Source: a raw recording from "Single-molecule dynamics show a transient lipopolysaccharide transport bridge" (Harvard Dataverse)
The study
The authors film single molecules of the machine that carries lipopolysaccharide (LPS) from the inner to the outer membrane, labelling one subunit at a time (LptA, B, C, D or E). Bacteria are inferred to be live Escherichia coli. Fast recordings serve tracking; slower ones, like this, serve spot lifetimes. Other recordings involve induced LptC variants or LpxC inhibition, with controls.

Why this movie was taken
It is one of many repeat recordings for lifetime measurement, not chosen as an example. Cells are untreated; there is no stimulus. The meaning of "LT16" is not given. Grey: LptC, the inner-membrane-anchored subunit, with unknown tag and dye. TIRF lights only the coverslip side of each cell; outlines are not shown. Single panel, 30.7 µm square crop, 0.080 µm per pixel after 2x enlargement. 150 frames, 500 ms exposure with dark gaps, unevenly 1.02-2.57 s apart (mean 1.18 s), 0 to 176.0 s of a 240 s recording. Lightly smoothed, static background subtracted, fixed contrast with saturation; no bleach or drift correction. Spots may vanish by bleaching, blinking or leaving the lit zone; some may be dye on glass.

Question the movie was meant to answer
How long do individual LptC spots stay visible, and do they move or stay in place?

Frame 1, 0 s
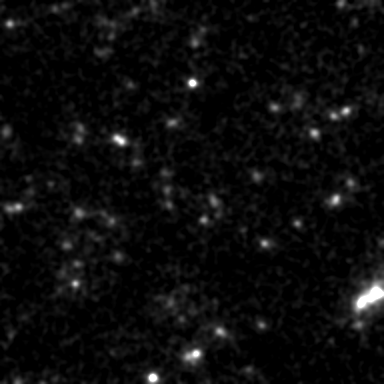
LptC is one link in the chain that carries LPS across the Gram-negative envelope. From other work, the ATPase LptB₂ powers LptF and LptG to pull LPS out of the inner membrane. LptC, anchored there by a single helix, passes it to LptA, which spans the periplasm to LptD/E in the outer membrane. Each incoming LPS is thought to push those ahead along this bridge. An LptC molecule in a complete bridge should be held nearly still by its slow outer-membrane partner, whereas unbridged LptC should diffuse in the inner membrane. Spot lifetime could therefore report how long bridges last, if bleaching and blinking can be separated from release.

At the start, untreated cells show a few dozen compact LptC spots, several in pairs or short rows that probably share a cell. Because a freely diffusing membrane protein would smear during a 500 ms exposure, compact spots favour slow or tethered molecules, while the faint hazy patches may be mobile LptC, out-of-focus molecules or cell autofluorescence. Isolated sharp spots could be dye on glass. The saturated elongated body at one edge is too bright for single molecules, perhaps a heavily labelled or damaged cell, or an aggregate. One frame cannot yet show lifetime or movement.

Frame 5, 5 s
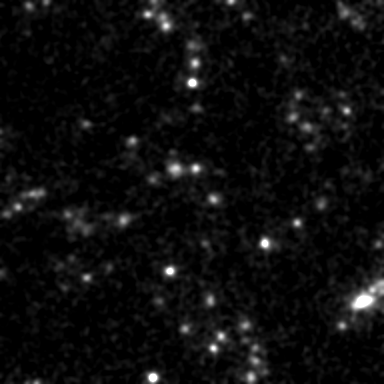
LptC appears to split into a few molecules that stay put for seconds and many that turn over within about a second. About six spots hold their position throughout, and one of them brightens and dims without moving, so LptC there may be bridged, although dye on glass would look the same. Most others last only one or two frames: a bright pair fades by 1 s and is gone by 2 s. One spot instead builds up, dim from 2 to 4 s and sharp at almost the same place by 5 s, which could be one LptC slowing or several arriving in turn.

Spots do not become scarcer overall, so bleaching alone cannot explain the losses. Mobile LptC probably slows, moves on around the cell or enters the lit zone, with blinking adding to the turnover. A curved haze at 2 s may be a molecule exploring the membrane during the exposure. The saturated body is brightest at one end by 5 s, which argues against a wholly inert aggregate. My earlier inference was too strong: a compact spot need not be tethered beyond its exposure.

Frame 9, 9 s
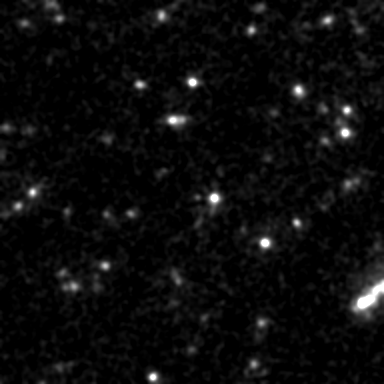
LptC still shows a small fixed population among much faster turnover, but the boundary between them is less clear-cut than my two-group description. Several spots keep their positions, the strongest three with little loss of brightness. Another weakens sharply at 6 s and recovers in the same place by 7 s. Blinking or a brief move out of the lit zone explains that better than release and recapture, so one dim frame should not end a lifetime.

Other spots occupy a middle range. Two new ones each hold still for two consecutive frames, one at 6 to 7 s and another at 7 to 8 s, before vanishing. These may be short-lived bridges or LptC pausing at LptB₂FG, although bleaching would end them just as abruptly. A spot seen at 5 s is undetectable until it returns, brighter, at the same position at 9 s, which could be one blinking molecule or a second LptC reaching the same site. Elongated, hazy signals elsewhere probably come from LptC moving during the exposure.

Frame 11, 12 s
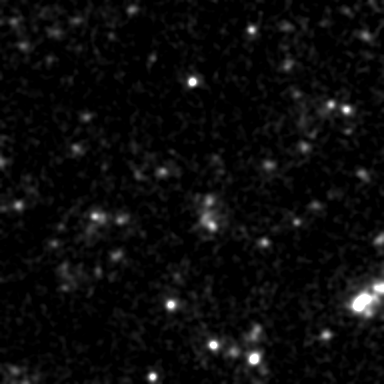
LptC now shows movement within what are probably single cells, not only spots switching on and off. Beside one anchored spot, a neighbouring LptC shifts about half a micrometre between 11 and 12 s while the anchored one stays put, which rules out stage drift. In mid-field, a sharp spot broadens and shifts by 11 s, then gives way to several spots and haze spread over about 2 µm. That length suits an *E. coli* cell, so LptC has probably left a slow or captured state and begun diffusing, although bleaching followed by new arrivals would look similar.

Elsewhere, a streak at 9 s is replaced by a compact spot at 11 s, which has almost gone by 12 s, suggesting a brief pause. Several bright spots first appear at 12 s, so turnover continues. A few spots remain fixed, but one dims progressively in place, perhaps through bleaching within a small cluster. The saturated body's bright parts keep rearranging, favouring a heavily labelled cell.

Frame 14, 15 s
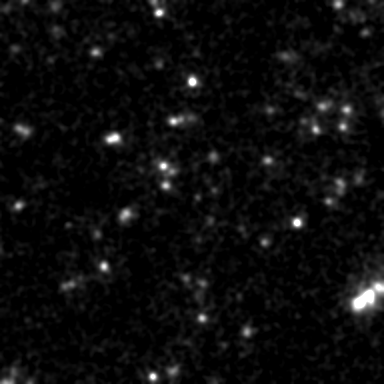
Several LptC molecules show at once along one mid-field region here, then fewer. Its haze resolves into two spots at 13 s and about six spots and patches over 4 µm at 14 s; only dim signal remains at 15 s. Mobile LptC pausing and moving on independently, with some bleaching, could produce such a brief peak by chance; a cell tilting out of the lit zone would look similar but is not needed. My 12 s inference of one released molecule now looks too simple, and 4 µm could be one long cell or two.

Elsewhere, LptC seems to return to a preferred site: one spot, sharp at 13 s and missing at 14 s, reappears, broader, in the same place at 15 s. Blinking or fresh LptC arriving at the same LptB₂FG would both fit. The site that dipped and recovered at 6 to 7 s dims again from about 10 s and is bright once more at 15 s, always in the same place, which looks more like one blinking emitter than repeated captures. Two strong spots hold throughout as likely bridges or glass-bound dye, whereas a third vanishes after two frames, by bleaching or release.

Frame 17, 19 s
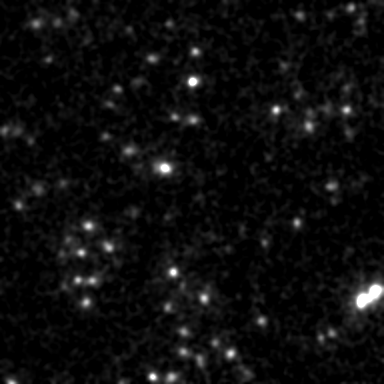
LptC turnover speeds up in two neighbourhoods while the anchored minority stays put. By 19 s, about six compact spots occupy an area roughly 6 µm long, probably more than one cell, and only one clearly continues from 17-18 s. A looser group of spots also appears nearby. The strongest fixed spots do not brighten, which argues against a field-wide focus change, so mobile LptC is probably pausing or entering the lit zone.

Near mid-field, one bright spot at 17 s gives way to two about 1.4 µm apart at 18 s, then to one between them at 19 s. LptC moving within one cell, or molecules replacing one another, could do this, so reoccupying a position is weaker evidence for a preferred site than I suggested at 15 s.

At least five positions persist. One dims until 18 s and partly recovers by 19 s, favouring blinking or axial movement over release. Another weakens from 15 to 19 s but is still there. Both lie about 2 µm from every other spot seen so far, so they may be label on bare glass and not LptC in a cell.

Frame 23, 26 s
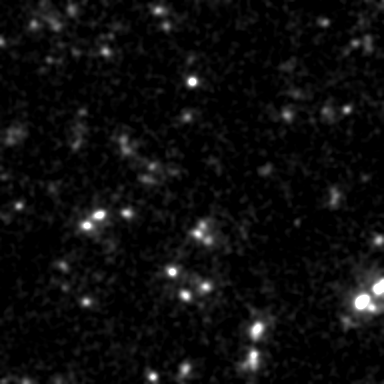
LptC mobility looks more graded than a split between fixed and mobile molecules. Six positions are essentially unchanged between 19 and 26 s, consistent with bridged LptC or dye on glass. In contrast, one of the brightest spots shifts by up to about half a micrometre from 20 to 21 s while elongating, weakens beside a streak at 22 s, brightens again nearby at 24 s and is gone by 25 s. Other LptC spots keep appearing in the same few micrometres, so this is probably inside a cell, with LptC loosely confined or exchanging there, or several molecules moving together.

Beside an anchored LptC, another spot recurs at nearly one position from 20 to 26 s while its neighbours change, perhaps a shorter-lived bridge. By contrast, one of the isolated positions present from the start is lost at about 25 s, by bleaching or detachment if it was label on glass.

Turnover is uneven: the lower group thins after 21 s, then two bright, elongated spots appear about 2 µm apart at 26 s, where almost nothing showed at 25 s. Their shared haze suggests several LptC molecules moving during the exposure. The saturated body now shows separate bright parts.

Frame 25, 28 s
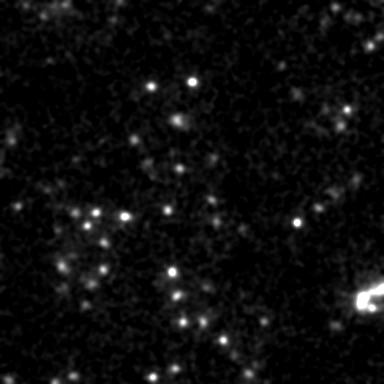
LptC channel signal brightens again at an isolated place here, and this is probably not a new capture. A position right of mid-field is dim at 26 s and one of the sharpest spots by 28 s, but the same position was already occupied at the start and has dimmed and recovered several times since, without moving. No other spot has come within about 2 µm of it, whereas LptC inside cells has neighbours. A blinking dye stuck to glass therefore fits best, though LptC in a very sparsely labelled cell remains possible.

The 26 s burst is brief: its two bright, elongated signals give way to weaker, displaced ones at 27 s and only dim spots by 28 s, so mobile LptC fits better than bridges. Meanwhile new LptC spots appear in the lower-left group.

Beside the anchored LptC, the spot I suggested was a shorter-lived bridge holds until 27 s, but lies about 0.7 µm away and elongated at 28 s. The anchored one does not move, so that LptC has either moved or been replaced, which weakens my reading. Several strong fixed spots persist.

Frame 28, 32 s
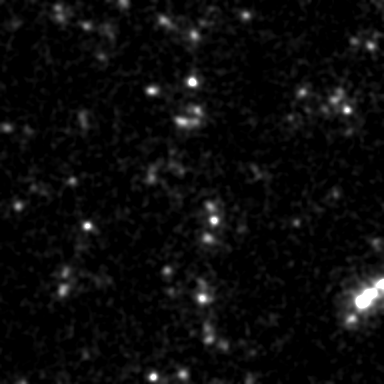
LptC mostly pauses briefly here, while a few molecules stay held throughout. Near mid-field, a dwell begins: an LptC spot sharp by 30 s holds its position to 32 s, when two spots flank it over about 2.6 µm, probably mobile LptC in the same cell. Because other LptC surrounds it, this is a better candidate for a real capture than the isolated spot right of mid-field, which merely dims and brightens in place from 28 to 32 s as it has from the start.

Fixed spots can also end. A strong one below mid-field, in place since 19 s, is steady until 31 s; at 32 s only a weaker spot remains, about 0.4 µm away. Others nearby do not shift, so release into the membrane or bleaching with a new arrival fits better than drift.

The lower-left group thins progressively, leaving one of its brighter spots, in place since 19 s, by 32 s; that LptC is the likeliest there to be bridged, unless it is glass-bound dye.

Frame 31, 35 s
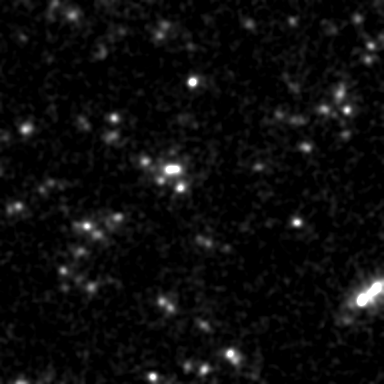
Single LptC dwells end within one frame here, inside what is probably a cell. The mid-field LptC that settled by 30 s stays sharp until 33 s, then is gone by 34 s, when a dim curved signal lies over 1 µm away. It was therefore visible for about 3-4 s. Release into the membrane could leave such a smeared trace, but bleaching beside another mobile LptC fits equally well.

Right of mid-field, the isolated flickering spot brightens again at 33 s in place and holds to 35 s. Its earlier dimming was therefore reversible, as expected of a blinking dye, and says little about bridge release.

Left of mid-field, haze gives way to several LptC spots over about 3.5 µm, including a saturated, elongated one at 35 s, probably two or more molecules close together. The lower-left group also refills. Several fixed spots barely change, so these bursts are local, as expected if mobile LptC molecules in each cell come and go independently.

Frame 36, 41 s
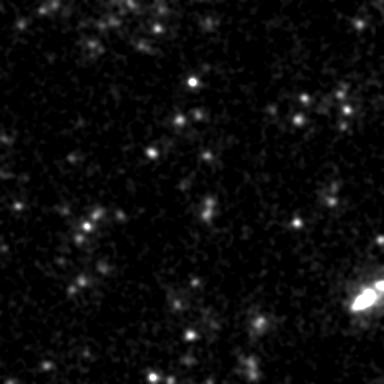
LptC thins out quickly in a cell left of mid-field, while anchored LptC elsewhere barely changes. The elongated saturated spot resolves into one bright spot in a row of about four over 3 µm at 37 s, supporting my reading of several molecules close together. By 38 s only dim patches remain. Bleaching of so many molecules in about a second is unlikely, but several pausing LptC molecules moving off at similar times would suffice, with no shared trigger needed. One LptC spot then shows near the old row at 39 s, sharpens about 0.3 µm away at 40 s and holds to 41 s, perhaps a new capture.

In the lower-left group, the LptC I called likeliest bridged stays in place as its neighbours come and go, which strengthens that reading without excluding dye on glass. At far right, another fixed LptC stands almost alone at 38 s before neighbours reappear. Below mid-field, two spots merge into one, sharp at 38 s, but a similar spot lies 1.2 µm away at 39 s, suggesting a pause rather than stable anchoring.

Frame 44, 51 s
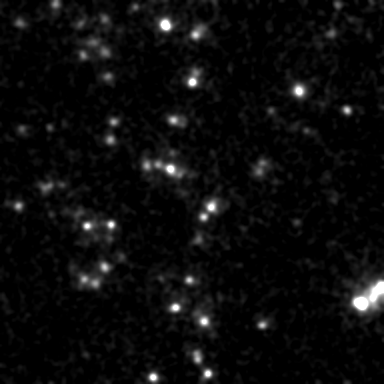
LptC keeps a few long-held molecules while mobile ones come and go around them. Detectable spots fall to about 34 at 47 s and recover to about 48 by 51 s. Molecules still in the membrane, rather than bleached, probably supply that return, with chance fluctuation in how many are slow and in the lit zone.

The LptC I suggested was newly captured left of mid-field is gone by 43 s, when a spot lies over 1 µm away, so any capture was brief. That probable cell shows a bright close pair at 45 s, almost clears by 47 s, and regains a row of spots over nearly 3 µm by 51 s.

Intermediate dwells recur. In the lower-left group, LptC holds one position from 45 to 47 s and is weaker there at 50 s. Another spot appears by 50 s beside the likely bridged LptC and stays to 51 s. Right of mid-field, the isolated fixed spot dims sharply at 47 s without vanishing and stays faint and fluctuating to 51 s. Blinking of dye on glass fits, so a dim or missing frame need not mean release.

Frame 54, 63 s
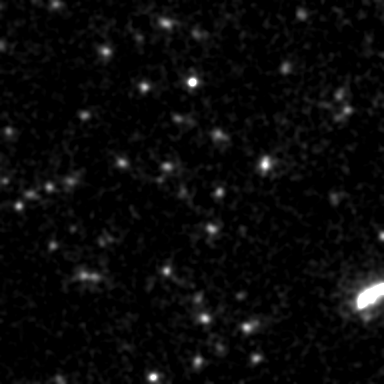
LptC channel signal is lost at several long-held positions over this interval while mobile LptC keeps redistributing. In the lower-left group, the LptC I judged likeliest bridged, held since 19 s, weakens at 54 s and is gone from its position by 57 s. This dwell of about 36 s among other LptC spots could have ended by bridge release or bleaching. At upper right, a fixed spot drops at about 58 s to roughly half its brightness and stays at that level in the same place, as if one of two dyes there had bleached or left. At least four positions still persist to 63 s, so the field has not shifted.

Right of mid-field, the isolated flickering spot is faint at 51 to 53 s, sharp at 57 to 59 s, dimmer at 60 s and gone by 63 s. It lasted about a minute with no other spot within 2 µm, so blinking then bleaching of glass-bound dye fits best.

Left of mid-field, the probable cell clears again by 53 s, then refills: one hazy signal at 57 s, two spots at 59 s, and spots spread over about 3 µm at 60 s. Diffusing LptC fits this recurrent emptying better than bleaching. Intervals of up to 2.5 s make individual mobile molecules hard to link.

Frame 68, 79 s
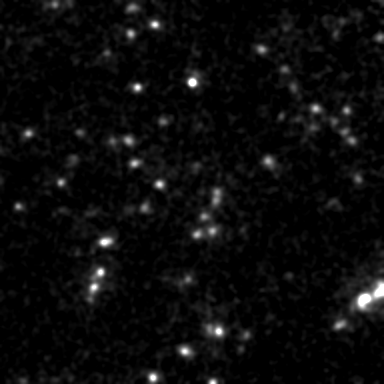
LptC keeps exchanging around a small held population that has shrunk to about four positions lasting the whole interval. Two stay bright and nearly constant, one near the top and one along the lower edge. Such steadiness could suit a long-lived bridge, but in 79 s almost no other spot has come within about a micrometre of either, whereas places inside cells are visited repeatedly, so glass-bound dye or an aggregate is more likely.

At upper right, the fourth, dimmer LptC holds its site while neighbours form a row of about four over nearly 3 µm at 69 s, then scatter. Mobile LptC sampling the same cell or adjoining cells fits best.

In the lower-left group, one LptC position recurs within about 0.3 µm from 69 to 79 s, hazy at 73 s and brightest at 79 s, while another holds from 77 to 79 s. Local confinement or repeated capture could explain this, as could blinking. Near mid-field, by contrast, a close pair at 69 s is gone by 71 s.

The saturated body separates into two bright parts from 73 s, probably through redistribution or partial bleaching in a heavily labelled cell; this does not establish division.

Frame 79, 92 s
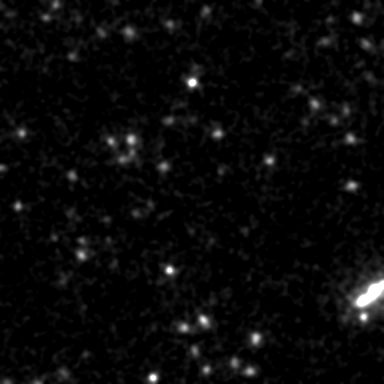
LptC held at one of the longer-lasting sites is lost here, while mobile molecules keep coming and going in nearby cells. Near the top, LptC in place since about 74 s holds to 90 s as a neighbour comes and goes, then is absent at 92 s, when a dim spot lies over 1 µm away. Bridge release, bleaching or blinking could end it. At upper right, the held LptC dims and brightens but stays within 0.1 µm of the same position through 92 s, as do the two brightest fixed spots, so the field has not shifted.

Right of mid-field, LptC appears to range over about 1.4 µm, then return near its starting point. One confined molecule or several replacing one another in one cell would fit; a single dye fixed to glass would not.

Below mid-field, LptC fills a region at 84 s, nearly clears by 90 s and refills by 92 s, too reversible for bleaching; independent arrivals and departures would suffice. The saturated body's parts rejoin brightly by 90 s, so my suggestion of partial bleaching at 79 s now looks unlikely; redistribution fits better.

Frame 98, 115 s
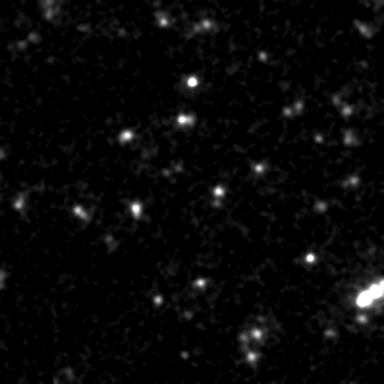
LptC begins a long dwell inside a cell here while one of the steadiest spots ends. Upper left of mid-field, LptC appears at about 104 s and stays within 0.1 µm of one position to 115 s, in a region where other LptC comes and goes. Capture into a bridge fits, though a chance stick to the glass beneath the cell is not excluded. Left of mid-field, LptC recurs within about 0.5 µm from 99 to 115 s, nearly vanishing at 104 s, which suggests confinement or reoccupation.

Right of mid-field, another spot is faint at 96 and 99 s at a site undetectable at 92 s, sharpens by 104 s and stays to 115 s. No other spot has come within almost 3 µm, so this at least 19 s dwell is probably label sticking to bare glass, not LptC entering a bridge.

The lower-edge spot, bright at 96 s, dims at 99 s and is gone by the next frame. One dim frame before complete loss is what a single bleaching or detachment step partway through an exposure would give. Nothing reoccupies the site, which favours dye on glass. Near the bottom edge, a saturated elongated signal at 99 s shrinks by 104 s as neighbours appear, nearly clears by 111 s, then partly refills, as mobile LptC would.

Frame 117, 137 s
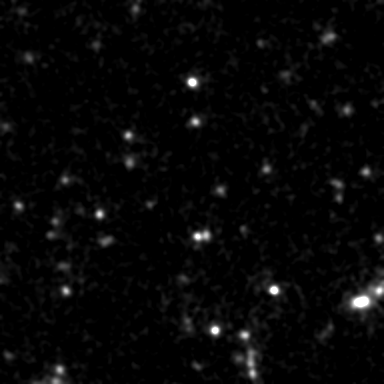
LptC channel signal wanders outside the cells here, while held LptC inside cells stays put. The isolated spot right of mid-field drifts about 0.8 µm between 115 and 119 s, then vanishes by 120 s just as an equally sharp, similarly bright spot appears about 4 µm away, where nothing had shown within 2.6 µm. One particle letting go of the glass and landing again is the simplest reading, though coincidence is possible. The new spot stays compact to 137 s while shifting through about 0.7 µm. A bridge moving with its outer-membrane partner fits poorly, since a 4 µm hop in about a second and the lack of other LptC around either place point to a loosely stuck dye or membrane fragment.

Upper left of mid-field, by contrast, LptC has held within about 0.1 µm for most frames from 104 to 137 s with other LptC around it, a better candidate for a bridge. Left of mid-field, LptC also keeps nearly one position from 118 to 133 s, dim, bright, then dim again, and is gone by 137 s. Blinking or reoccupation fits better than one steady bridge. Elsewhere mobile LptC still redistributes: near the bottom edge, it forms a row over about 3 µm at 137 s, probably along one cell.

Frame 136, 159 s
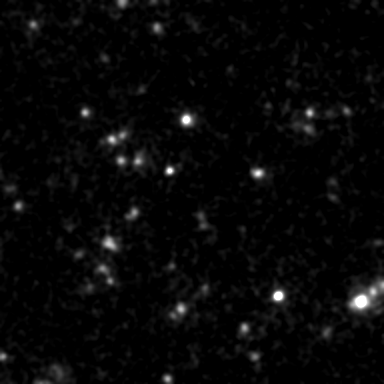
LptC channel signal is lost at the last steady bright anchor here. That spot, near the top, stays in place at almost full brightness to 149 s, is weaker at 150 s, then is absent from 152 to 159 s. One partial frame before complete loss fits a single bleaching or detachment step within an exposure. Almost no other spot has come near it, so glass-bound dye is likelier than a bridge. Another spot shows about 2.4 µm away at 152 and 156 s, too far to link confidently. A dimmer LptC at far left holds one position throughout, so neither drift nor refocusing explains the loss.

The wandering spot drifts a further 0.6 µm or so by 145 s and disappears, shows dimly at its last position at 150 s, is faint or absent until about 154 s, then is bright again by 156 s within about 0.2 µm. Blinking of one slowly moving emitter fits best; a cluster's dyes would rarely all darken together. Its isolation still argues for loose label outside the cells.

Near mid-field, mobile LptC still fades and brightens over about 2 µm, and a bright spot below it lasts only around 156 s, probably a brief pause.

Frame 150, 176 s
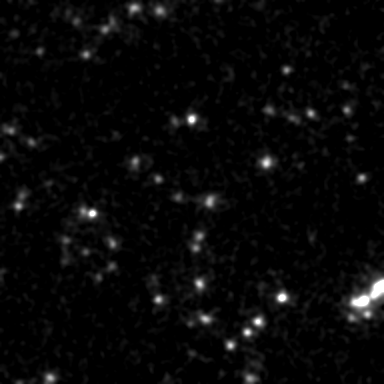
LptC still starts, holds and ends dwells of many seconds this late in the movie. Left of mid-field, LptC appears by 162 s where none showed at 159 s, then keeps nearly one position, dims sharply at about 175 s and is bright again at 176 s. Capture into a bridge fits, but so do blinking or successive arrivals. Near mid-field, another LptC stays sharp in place from 159 to 174 s, then is gone by 176 s, leaving only a dimmer spot about 1.1 µm away. Both lie among other LptC spots, so they are probably in cells. Release or bleaching could end the second; the unmoved far-left LptC excludes drift.

The wandering spot stays bright and compact for most of the interval, with little net displacement. It blurs and elongates at 174 s, then lies about 0.7 µm away at 176 s, so its motion is uneven. No other spot joins it, which still favours loose label over LptC in a cell.

Below mid-field, LptC still comes and goes, with three spots in a row over nearly 3 µm at 176 s. Detected spots have fallen by only about a third since the first half minute, so mobile LptC probably keeps supplying new dwells despite bleaching, but these lifetimes alone cannot separate bridge release from dye loss.

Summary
LptC is the inner-membrane link that takes LPS from LptB₂FG and passes it to LptA, which, as known from other work, reaches LptD/E in the outer membrane. Bridged LptC should be nearly still, whereas unbridged LptC should diffuse. Over 176 s, short-lived LptC spots trace out rods, evidently the cells. About two thirds of spots over cells held a position for one frame, and only about 4% for five frames or more. LptC numbers in each cell rose and fell, as at 14-15, 37-38 and 84-92 s, but no more than independent molecules would. A few LptC molecules inside cells held for tens of seconds, for example 19-55, 104-137 and 159-175 s. Most of the brightest, longest-lasting spots instead lay in bare or nearly bare places: the flickering one (0-62 s), the lower-edge one (lost at about 100 s), the one near the top (lost at about 150 s) and the wanderer. They are probably label on glass. Detected spots fell by about a third, so mobile LptC kept supplying new dwells.

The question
Partly. LptC does both: some spots stay in place while others move. Most in-cell spots keep a position for only 1-2 s, partly because mobile LptC moves between frames. A small minority stay for 10 s or more, and the best in-cell examples lasted about 16-36 s. Positions held for 100-176 s should not be counted as bridges without cell outlines: the two brightest were almost never visited by other LptC, and in a companion recording with cell outlines some LptC-channel spots stayed fixed well away from any cell. The far-left and upper-right positions, occupied to 176 s, lie near cells and remain undecided; the upper-right one halved in brightness at about 58 s, as if two dyes became one. Visible lifetime is not bridge lifetime: bleaching, blinking and leaving the lit zone end spots too, and replacement can prolong them.

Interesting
1. An isolated spot drifted from 115 s, vanished by 120 s, and a similarly bright one appeared at once about 4 µm away, then wandered to 176 s. It looks like a bridge moving with its outer-membrane partner, but is probably loose dye or a membrane fragment. The motion is certain; identity across the hop is only moderately so. Cell outlines and a strain without the tag would test this.

2. LptC seemed to appear and clear almost together within cells. Counts within cells vary no more than chance predicts, and different cells are uncorrelated, so neither shared changes in mobility nor tilting is needed. Confidence is fairly high for the cells measured. Faster imaging with a second membrane protein would reveal any weaker coupling.

3. LptC left of mid-field held or reoccupied one place from about 92 to 131 s, flickering, among other LptC. Stable LptB₂FG sites, blinking or a bridge could explain this; confidence is low. Co-imaging LptB or LptD, varying laser power and using LptC unable to bind LptA would help.

